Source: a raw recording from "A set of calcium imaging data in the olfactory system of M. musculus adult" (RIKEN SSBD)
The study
In vivo two-photon GCaMP imaging of the adult mouse olfactory system, from sensory neurons and their axon terminals to mitral/tufted cells. The collection was made to compare activity during nasal airflow (natural breathing, artificial sniffing, continuous flow) and during odors at several dilutions.

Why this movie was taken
It is one odor trial of a series, in a living tracheotomized mouse with artificial sniffing (one cycle per 0.6 s, inferred). Odor: ethyl hexanoate 1:100 (dilution from the file name). GCaMP3, brighter when calcium rises, is in mitral/tufted cells (dendrites in glomeruli, inferred). Both panels show the same 509 x 509 µm field. Left: fluorescence, gray. Right: dF/F against the mean of 48-53 s; black no change, red to yellow to white increase, blue to cyan decrease. 88 frames, 0.429 s apart, from 39.9 to 77.3 s of an 81 s recording. Odor time is not recorded; onset near 55 s is inferred from other trials. Three-frame running mean, blurred dF/F, no motion or bleaching correction; single sniffs are not resolved, and flicker or banding may be aliasing.

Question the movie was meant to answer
Does fluorescence change around the inferred odor time, and if so where, in which direction and for how long?

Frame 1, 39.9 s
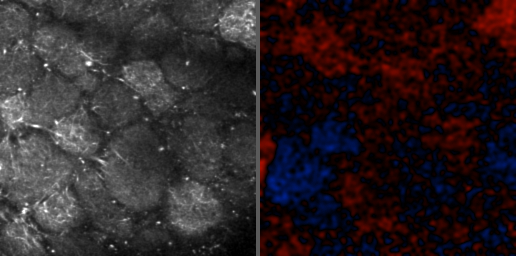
The mitral and tufted cells of the olfactory bulb are seen here through their dendritic tufts, which fill rounded glomeruli, mostly about 90-150 µm across, with a few of only 30-50 µm wedged between them. Each glomerulus normally receives axons from sensory neurons expressing one odorant receptor. Those axons release glutamate onto the tufts, while periglomerular and short-axon cells adjust the gain and inhibit neighbours. GCaMP3 therefore reports the output neurons' calcium, the net result of excitation and inhibition, rather than sensory input alone. Brighter glomeruli show a fine mesh of dendritic branches, and bright processes running between glomeruli are probably dendrites entering or passing them. Resting brightness may reflect expression or depth as much as activity.

The experiment will ask which glomeruli ethyl hexanoate, a fruity ester, excites or suppresses while artificial sniffing keeps air moving through the nose. In other work, airflow alone drives sensory neurons in many glomeruli [PMC13116878].

Well before the inferred odor onset, the network is near rest but not uniform. Calcium signal is slightly below the later reference in a large glomerulus and its bright neighbour, and about 13% above it in a corner glomerulus. Because these small differences follow glomerular outlines, they probably include spontaneous or sniff-coupled activity shared within each tuft, although aliased sniffing or slow drift could contribute.

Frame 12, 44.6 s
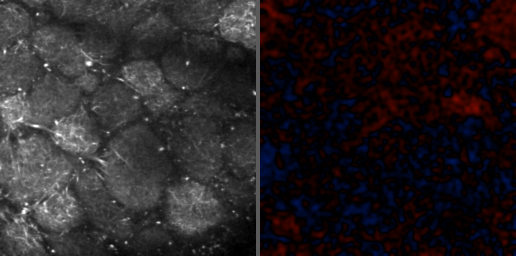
The output neurons remain near rest, with no sustained excitation or suppression in any glomerulus. The calcium deficit in the large glomerulus and its bright neighbour is gone within about a second, which makes slow drift or bleaching an unlikely cause. It fits a brief dip in activity shared by the tufts of each glomerulus, though aliased sniffing or slight tissue movement could also produce it.

Weak rises then come and go in different places: around the formerly low pair and in the bright, densely branched glomerulus near 42.5 s, and now in a small patch of dim neuropil on the other side of the field. None is yet distinguishable from baseline flicker. Ongoing airflow-driven input and spontaneous glutamate release, balanced by periglomerular inhibition, probably contribute. The corner glomerulus is again slightly above reference after fading in between, so its elevation is not steady either. This variability sets the background any odor response must exceed.

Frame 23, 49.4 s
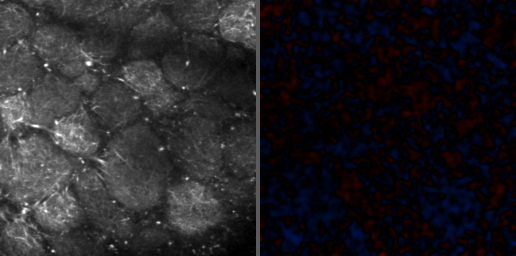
The mitral and tufted cells are still at rest, and none of their tufts holds a change for more than a second or two. Small calcium dips do follow glomerular outlines. The large glomerulus and the bright, densely branched one fall slightly near 46.3 s, and a small bright glomerulus beside the large one dips near 47.6 s. The broadest change is a rise at 48.1 s, shared by a dim glomerulus and the bright neighbour of the large one, while the densely branched and small bright glomeruli are slightly low. Tufts sharing one glomerulus receive common sensory input and periglomerular inhibition, so they probably fluctuate together, though these changes barely exceed the flicker.

The corner glomerulus swings from above to below reference and back again. Several tufts swing about every 1.5 s, the period at which 0.6 s sniffs would alias at this frame rate, so part of the fluctuation is probably sniff-locked. The dim neuropil patch fades but rises weakly again in the same place near 48.5 s, hinting at a recurrent local source.

The quieter map now is partly built in, because this moment belongs to the reference period, so it does not show that activity has fallen.

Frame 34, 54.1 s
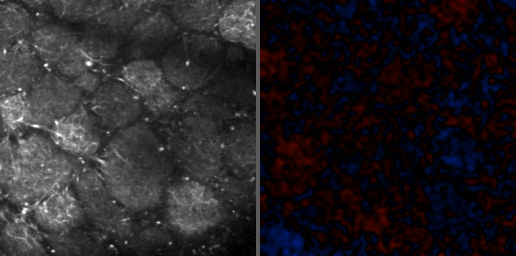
The mitral and tufted cells show no sustained response just before the inferred odor onset, but their activity fluctuates glomerulus by glomerulus. The clearest case is a small, dim glomerulus wedged between larger ones: its calcium signal falls at 50.2 s, is lowest at 51.1 s while tufts beside it sit slightly above reference, and has lost the deficit by 52.4 s. A dip confined to one glomerular outline is hard to explain by whole-field movement or bleaching. It fits a brief loss of shared sensory drive or extra periglomerular inhibition, though aliased sniffing remains possible.

Other glomeruli change at different times. The bright, densely branched one rises briefly at 50.2 s. The large one is low at 51.9-52.4 s and slightly high now. A glomerulus at the field's edge beyond the small bright one, slightly raised at 50.2 s, is low from 52.4 s until now, while the corner glomerulus seen earlier stays within a few percent of reference. Such staggered swings suggest partly independent drive to each glomerulus, or different phases of the same sniff cycle. The large glomerulus's present rise is no bigger than these swings, so it cannot be called an odor response.

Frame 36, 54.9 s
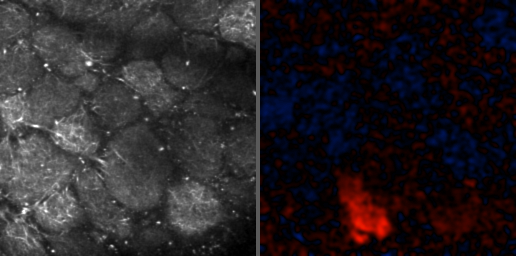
The output neurons of two adjoining dim glomeruli, squeezed between the small bright glomerulus and the big oval one, have begun a strong calcium rise, the first to exceed the baseline swings. A faint patch at 54.1 s spreads through both by 54.5 s and is much stronger at 54.9 s, most of all in the lower one. The climb continues instead of reversing and stops near glomerular borders, which argues against movement or aliased sniffing.

It starts close to the inferred odor time, so ethyl hexanoate probably activates sensory neurons whose receptors bind it well, and their glutamate depolarizes these tufts. Frame averaging blurs the exact onset. The adjoining position may reflect similar receptor tuning, or dendrites overlapping at the border.

The bright, densely branched glomerulus rises only weakly. Small dips at the field's edges and in dim neuropil could be early lateral inhibition, but they remain within baseline flicker. The large glomerulus's earlier rise has faded, confirming it was not the response.

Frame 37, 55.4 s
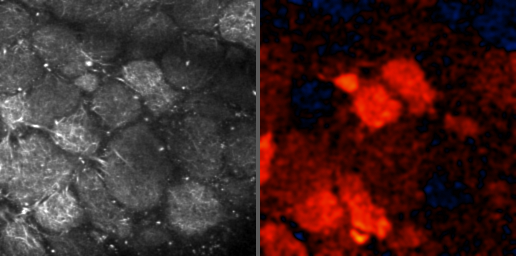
The odor response has spread from two glomeruli to a scattered set across the bulb. Mitral and tufted tufts now rise strongly in a tiny wedge-shaped glomerulus, the round one beside it, the bright elongated area next to that, and the small bright glomerulus beside the first responders, with others at the field's edges. The first pair keeps climbing, most at its lower tip. Because strong rises stop at glomerular borders and skip intervening glomeruli, separate sensory inputs probably recruit them, rather than excitation spreading from the first pair. The roughly one-frame delay may reflect weaker receptor affinity or a later sniff, though averaging blurs it.

The large glomerulus rises only weakly and the big oval one barely, perhaps through weak drive or out-of-focus signal. A dim glomerulus beside the wedge dips slightly, consistent with lateral inhibition but still near flicker size. The dips at the left edge have reversed, weakening the earlier suggestion of inhibition there, and the weak rise in the bright, densely branched glomerulus has not held.

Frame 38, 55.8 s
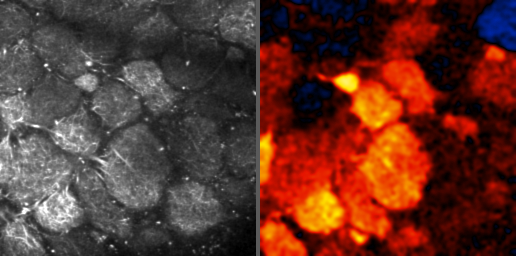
The big oval glomerulus has joined the odor response late and abruptly: its mitral and tufted tufts go from almost no change to a strong calcium rise filling its outline in one frame, and the raw signal brightens too. This corrects the earlier suggestion that its drive was simply weak. It touches the first responders but lagged them by about a second, so glutamate spilling across the border is unlikely. Its sensory neurons may need another sniff to reach threshold, or inhibition may have delayed its output.

The wedge, its round neighbour and the small bright glomerulus climb steeply, while the first pair rises little more, perhaps as inhibition or adaptation balances its drive. The large glomerulus now rises moderately.

The corner glomerulus has deepened into a uniform dip ending at its border, the best candidate yet for lateral inhibition, though it swung at rest and must persist to count. The dim glomerulus beside the wedge stays only faintly low.

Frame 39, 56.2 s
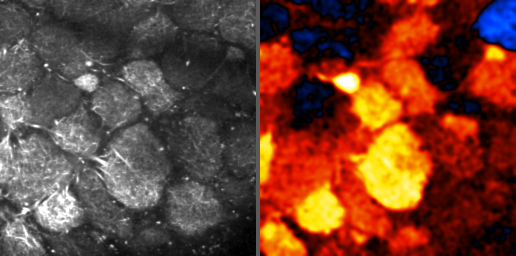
The odor response is now clearly two-sided: most recruited output neurons gain calcium while those of the corner glomerulus lose it. The corner dip nearly doubles, to about 27% below reference, and stays within the glomerular outline, while the tiny glomerulus touching it rises strongly. Opposite changes across one border argue against movement or bleaching and strengthen the case for real suppression. Periglomerular or short-axon cells driven by active glomeruli could inhibit these tufts, but loss of ongoing glutamate is at least as likely, for instance if ethyl hexanoate blocks their receptor's airflow-driven input. In other work, suppressed mitral and tufted calcium nearly always came with a fall in glutamate reaching the same glomerulus [PMC8059884]. The dim glomerulus beside the wedge remains only faintly low.

The big oval, the wedge and the small bright glomerulus climb further, while weaker responders at the right edge and above the bright elongated area reach moderate levels, probably as input accumulates over sniffs. The lower first responder instead slips back slightly, most visibly at its tip, while the upper one holds. Early inhibition or receptor adaptation could explain this, but one small step is not yet a decay.

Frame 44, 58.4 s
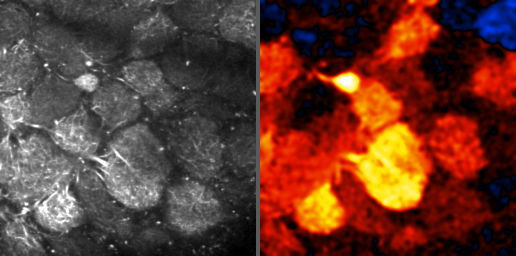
The odor response is splitting by time course: some output neurons hold much of their calcium while others fade, so the pattern changes although the odor probably continues. The big oval peaks near 56.7 s, then loses about a fifth of its rise; the wedge loses about a tenth, and the small bright glomerulus and the wedge's round neighbour about a quarter. The bright elongated area loses nearly two-thirds, and the tiny glomerulus beside the corner almost everything within two seconds. The first pair also separates: the lower one loses more than half its rise, while the upper one keeps two-thirds. Receptor adaptation or growing periglomerular inhibition could explain the selective fading; odor clearance alone fits poorly.

A dim glomerulus beside the big oval joins late. Calcium is highest at its upper edge at first, then rises through the whole outline by 57.1 s and holds, perhaps through weaker receptor binding or release from inhibition.

Processes leaving the wedge and big oval share their strong signals, suggesting that calcium also rises in connected dendrites.

The corner dip has lasted over two seconds, outlasting its resting swings and supporting real suppression, though it weakens by about a third. The dim glomerulus beside the wedge has returned to reference.

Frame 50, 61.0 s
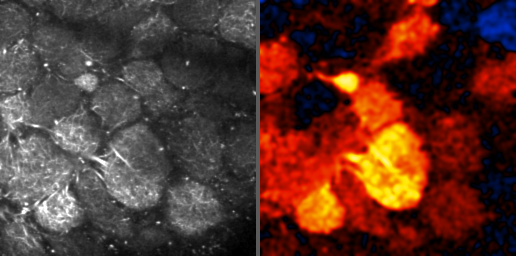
The odor response is narrowing, but unevenly: some output neurons keep losing calcium while others hold a steady level. The late-joining glomerulus beside the big oval, still near its peak at 58.8 s, fades from 59.2 s and has lost about half its rise by 61.0 s. The bright elongated area has returned to near reference. The wedge loses almost a third, while the round neighbour, small bright glomerulus and big oval lose only about a seventh. Weak drive does not predict fading, because the upper and lower first responders, the large glomerulus and the densely branched one barely change. Falling odor concentration, which should silence weakly driven receptors first, therefore fits poorly; adaptation or inhibition that differs between glomeruli fits better.

The big oval stays strongly active. GCaMP3 normally dims within about a second once calcium falls, so its tufts probably still receive drive. The tuft loses about a seventh of its signal, slightly more on the flank facing the late joiner, while a process crossing it and the dendrites leaving it hardly fade, suggesting that its branches do not share calcium equally.

The corner dip has now lasted over five seconds, making sustained suppression likely. The dim glomerulus beside the wedge slips slightly below reference again, still near flicker size.

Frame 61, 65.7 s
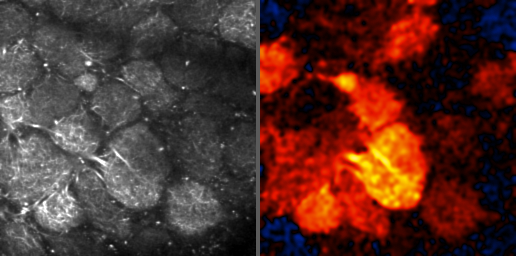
The odor response is waning slowly without switching off: output neurons still receive drive, but less of it. The wedge loses over a third of its calcium over nearly five seconds and the small bright glomerulus about a quarter; the big oval eases by about a sixth, and the wedge's round neighbour wavers around a slight decline. This is much slower than GCaMP3's own decay, so a sudden end of sensory input is unlikely. Receptor adaptation, sustained periglomerular inhibition or gradually falling odor could each explain it. The big oval's dendrites and crossing process hardly fade and still stand above much of its tuft, so the uneven calcium persists. The late joiner falls to about a quarter of its peak.

The corner dip persists after ten seconds but has become shallower step by step, now between about 6% and 13% below reference with small swings. Its suppression may be weakening as the active glomeruli fade. The dim glomerulus beside the wedge again drifts back to reference, so its suppression remains unproven.

The lower first responder wavers without trend, and the left-edge glomerulus's latest rise is similarly small. The edge glomerulus beyond the small bright one, strongly excited at odor onset, has slipped slightly below reference, but must stay there to count.

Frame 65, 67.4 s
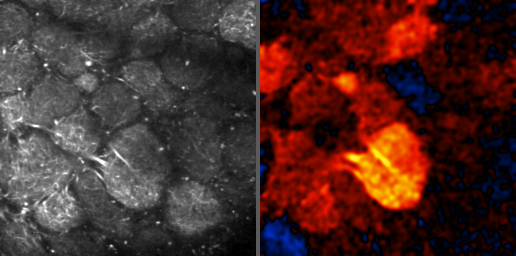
The odor response breaks its slow decline and drops almost together across many active glomeruli, probably because sensory drive has fallen sharply. Until 67.0 s the tufts barely change. Then, within one frame, the small bright glomerulus, first responders and wedge's round neighbour lose about half their calcium, the densely branched one nearly all of it, and the wedge less. Such synchrony fits odor offset or rapid clearance better than separate receptor adaptation. The big oval and its dendrites dim only slightly, perhaps because residual odor still drives it.

Suppression lifts in the same frame: the corner glomerulus, still about 10% low at 67.0 s, is back at reference, and the dim glomerulus beside the wedge rises above it. Both are the opposite of the active tufts' change, as expected if the odor had been suppressing them through inhibition or by reducing their sensory input. Other tufts go the other way. The bright elongated area falls below reference within its outline, possibly as inhibition outlasts its excitation, and the dip in the edge glomerulus beyond the small bright one deepens. These one-frame changes still need to persist.

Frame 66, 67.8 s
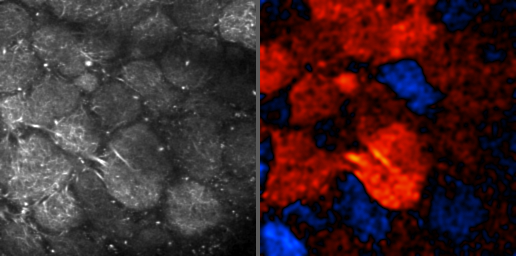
The odor response collapses further, and the big oval now joins. Its mitral and tufted tufts lose almost half their calcium within a frame, one step after the other responders, so residual odor did not hold it up for long. A second successive drop supports loss of sensory drive, probably odor offset, with its true speed blurred by frame averaging. Its dendrites and crossing process dim too but stay highest, so clearance there may be slower.

The first responders do more than return to rest: both fall below reference within their borders. The bright elongated area also deepens its dip, and the edge glomerulus beyond the small bright one falls to about 25% below reference, the deepest of all. These tufts were all excited by the odor. Lingering periglomerular inhibition or reduced spontaneous input from adapted sensory neurons could cause this post-excitatory suppression. The corner glomerulus, which the odor suppressed, instead stays at reference, so its release was more than a one-frame change.

The wedge and its round neighbour keep fading, while the dim glomerulus beside the wedge stays raised and the large glomerulus holds a moderate rise. These opposite changes argue against a uniform focus shift.

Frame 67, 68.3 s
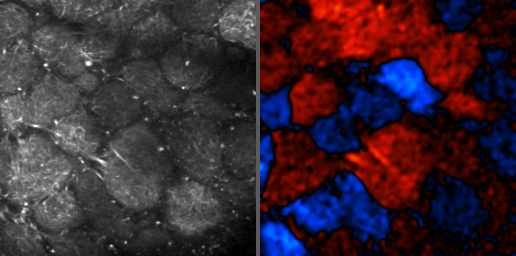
The collapse of the odor response continues into a broader post-excitatory suppression: more tufts now fall below rest instead of stopping there. The wedge loses all its remaining calcium rise in one frame. Its round neighbour, the bright neighbour of the large glomerulus and the small bright glomerulus join the first responders below reference, and the bright elongated area deepens to about 27% below. Removal of odor drive alone would return these cells to baseline, so lingering periglomerular inhibition or reduced spontaneous input from adapted sensory neurons probably adds to it.

The big oval drops again but stays elevated, with its dendrites and crossing process still highest. Offset therefore differs between glomeruli, perhaps reflecting receptor affinity.

The dim glomerulus beside the wedge stays clearly above reference for a third frame, and the corner glomerulus edges above it, so neither release was a flicker. A glomerulus flanking the elongated area also brightens, visibly in the raw signal. It was unexcited during the odor, as was the dim one, so rebound or disinhibition is more likely than lingering excitation, although a local focus shift remains possible.

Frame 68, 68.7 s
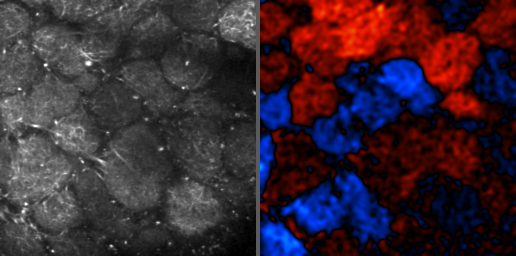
The big oval glomerulus's mitral and tufted cells now lose most of their remaining calcium elevation in one frame, nearly ending their odor response after the other strong responders. Its dendrites and crossing process fall with it, the process dimming in the raw signal too. They no longer stand clearly above the tuft, so their lag lasted only a frame or two and does not support a lasting difference in clearance. Loss of residual sensory drive probably explains this.

Post-excitatory suppression persists in the first responders and small bright glomerulus, favouring lingering inhibition or reduced sensory input over flicker. The deeply suppressed elongated area eases slightly, while the wedge's round neighbour, between it and the big oval, dips a little more.

The corner glomerulus overshoots, rising to about 13% above reference: the tufts the odor suppressed most now rebound. The glomerulus flanking the elongated area brightens again, as do tufts across the upper field, and the dim glomerulus beside the wedge stays raised. Clearer branches in the upper field could suggest a focus change, but the same tufts rise at this moment in two other trials of this odor, so an odor-off rebound or disinhibition is more likely than chance movement.

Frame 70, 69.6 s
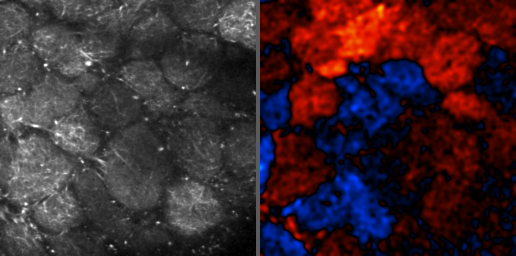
The output neurons have entered an after-odor phase in which odor excitation is largely gone and post-excitatory suppression lifts in some glomeruli only. The big oval's tufts settle around reference, with shallow deficits now on the flank facing the first responders, so it completes its return without the deep undershoot seen elsewhere. The bright elongated area regains calcium over both frames but remains low. The edge glomerulus beyond the small bright one recovers more than half of its deficit, and the bright neighbour of the large glomerulus about half by 69.1 s. The first responders do not ease, and the wedge's round neighbour stays low. Fading periglomerular inhibition, or sensory neurons recovering from adaptation, could explain this staggered recovery.

The corner glomerulus holds its overshoot at 12-14% above reference. The rise in the upper field and the flanking glomerulus also persists, so all are more than one-frame flicker. A small patch at the lower edge of the upper tufts jumps higher at 69.6 s and brightens in the raw signal. Rebound or disinhibition is the likelier reading, though a local focus change cannot be excluded for the patch.

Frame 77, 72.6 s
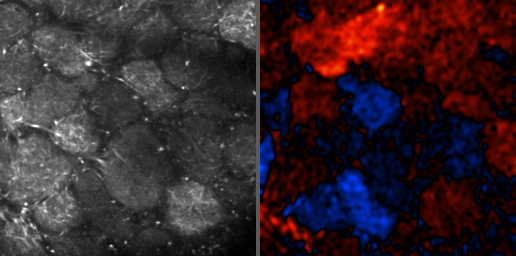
Recovery from post-excitatory suppression is splitting by glomerulus, so inhibition and sensory drive probably reset at different rates. The bright elongated area climbs from clearly low at 69.6 s to around reference by 70.4 s and stays there. The edge glomerulus beyond the small bright one, still low at 70.9 s, is near reference from about 71.3 s and holds there. The wedge's round neighbour, between the elongated area and the big oval, remains low throughout its outline, and the first responders stay about 20% low; their sensory neurons may still be adapted, or their local inhibition more persistent. Suppression that outlives the odor by several seconds fits lingering network inhibition or a lasting fall in sensory glutamate.

The corner glomerulus stays above reference throughout, though it swings and begins to decline. The flanking glomerulus loses calcium gradually, the upper tufts only slightly, as fading rebound would. The late joiner beyond the big oval newly dips slightly by 71.7 s, so it too ends up below rest, while its right-edge neighbour rises. Both small changes persist, which argues against bleaching but not local movement.

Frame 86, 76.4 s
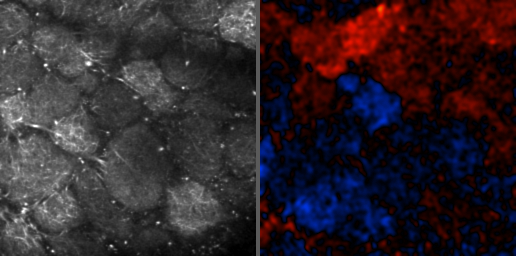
The first responders finally begin to recover from post-excitatory suppression, about seven to eight seconds after the odor response collapsed. Their calcium stays clearly low until 74.3 s, rises by 75.2 s and has regained about half of the deficit by now, with the upper one also regaining raw signal. Their earlier stall was therefore a delay, not a permanent loss of signal. Sensory neurons leaving adaptation, or local periglomerular inhibition fading, could explain it.

The neighbouring small bright glomerulus does not recover with them and is now the lowest of that group. The wedge and its round neighbour, between the elongated area and the big oval, also stay low to their borders. Suppression therefore seems to be set locally rather than by one network-wide signal.

Tufts in the upper field and at the right edge lose more of their rise. The corner glomerulus remains several percent above reference, still swinging, so its rebound has outlasted eight seconds. The late joiner beyond the big oval stays shallowly low without a clear trend. The large glomerulus slips from slightly above to slightly below reference, a change still near flicker size.

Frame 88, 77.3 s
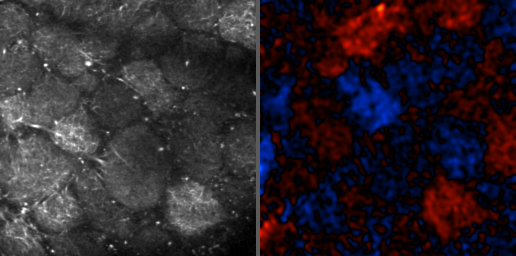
The output neurons return to mostly local fluctuations around rest, though recovery is incomplete. The first responders regain nearly all their remaining calcium over these two frames and now sit near reference, so their post-excitatory suppression lasted roughly nine seconds. The small bright glomerulus also becomes shallower, so it probably recovers with a lag. Fading periglomerular inhibition or sensory neurons leaving adaptation probably explains both. The wedge and its round neighbour stay low to their borders, about 13-15% below reference, and the late joiner beyond the big oval remains slightly low.

The bright, densely branched glomerulus, weak at 76.9 s, rises through its whole outline at 77.3 s. It showed brief rises at rest, so shared spontaneous or airflow-driven input is more likely than a delayed odor response. Meanwhile the corner glomerulus falls from clearly above reference to slightly below it, the bright elongated area also slips slightly low, and the upper tufts' rise shrinks to a core. The corner's rebound may be ending, but these abrupt, opposite changes could also be aliased sniffing, which already made these tufts swing at rest.

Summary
Mitral and tufted cells receive glutamate from sensory neurons in each glomerulus, while periglomerular and short-axon cells probably adjust and inhibit them. GCaMP3 in their tufts reports the net result. From 39.9 to 54.1 s the tufts fluctuated weakly around rest, glomerulus by glomerulus, partly at the period expected for aliased sniffing. Calcium rose in two adjoining glomeruli from about 54.5 s, then in a scattered set by 55.4 s; the big oval joined abruptly at 55.8 s. Some glomeruli stayed active, while the bright elongated area faded to near reference by 61.0 s. The corner glomerulus was suppressed from 55.8 to 67.0 s. Most responders dropped between 67.4 and 68.7 s, probably because odor drive ended. Many then fell below rest, while the corner, the dim glomerulus beside the wedge, the flanking glomerulus and upper tufts rose above it. Recovery was staggered: the first responders took until about 77 s, and the wedge and its round neighbour were still low at the end.

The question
Yes: fluorescence changes close to the inferred odor time. Increases dominate, confined to particular glomeruli; they start at 54.5-55.8 s (see 55.4 s) and last from about two seconds to about 13 s (see 61.0 s). The corner glomerulus decreases from 55.8 s, to about 27% below reference at 56.2 s, weakens gradually, returns to reference at 67.4 s and then stays mostly 5-19% above it until 76.9 s (see 68.7 s). After the collapse, decreases mark former responders, and some are still low at 77.3 s.

Two other trials of the same odor show nearly the same places, directions and times, including the corner's suppression and rebound, the undershoots and the upper-field rise, so these are reproducible events rather than chance focus shifts. Small baseline swings remain uncertain because of aliasing. Without recorded odor timing or a blank trial, the movie cannot prove that ethyl hexanoate caused the changes.

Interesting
1. Opposite after-effects: most glomeruli that the odor excited undershoot, while the corner glomerulus that it suppressed overshoots (see 68.7 s). The big oval, among the most strongly excited, barely undershoots, so response strength alone does not set the effect. Inhibition or altered sensory input could explain it; in other work, suppressed mitral/tufted calcium nearly always came with reduced glutamate [PMC8059884]. Sure of the pattern, unsure of the cause; image glutamate and calcium together, then block GABA receptors locally.

2. The big oval reaches half its rise about 0.65-1 s after the first responders and 0.4 s after its round neighbour, yet becomes one of the strongest and most sustained. Similar delays recur in both other trials. Slow receptor recruitment or early inhibition could delay it. Fairly sure of the delay, unsure of the cause; image faster, locked to sniffs, across dilutions, with sensory input recorded alongside.

3. Tufts in the upper field creep up from about 62 s and brighten sharply as the odor response collapses, together with the glomerulus flanking the elongated area; an upper core persists at 77.3 s. This could be disinhibition or an odor-off response. Moderate confidence, because it recurs across trials although branches also look clearer at 68.7 s. Volume imaging with a calcium-insensitive marker, plus varied odor duration, would separate activity from focus.

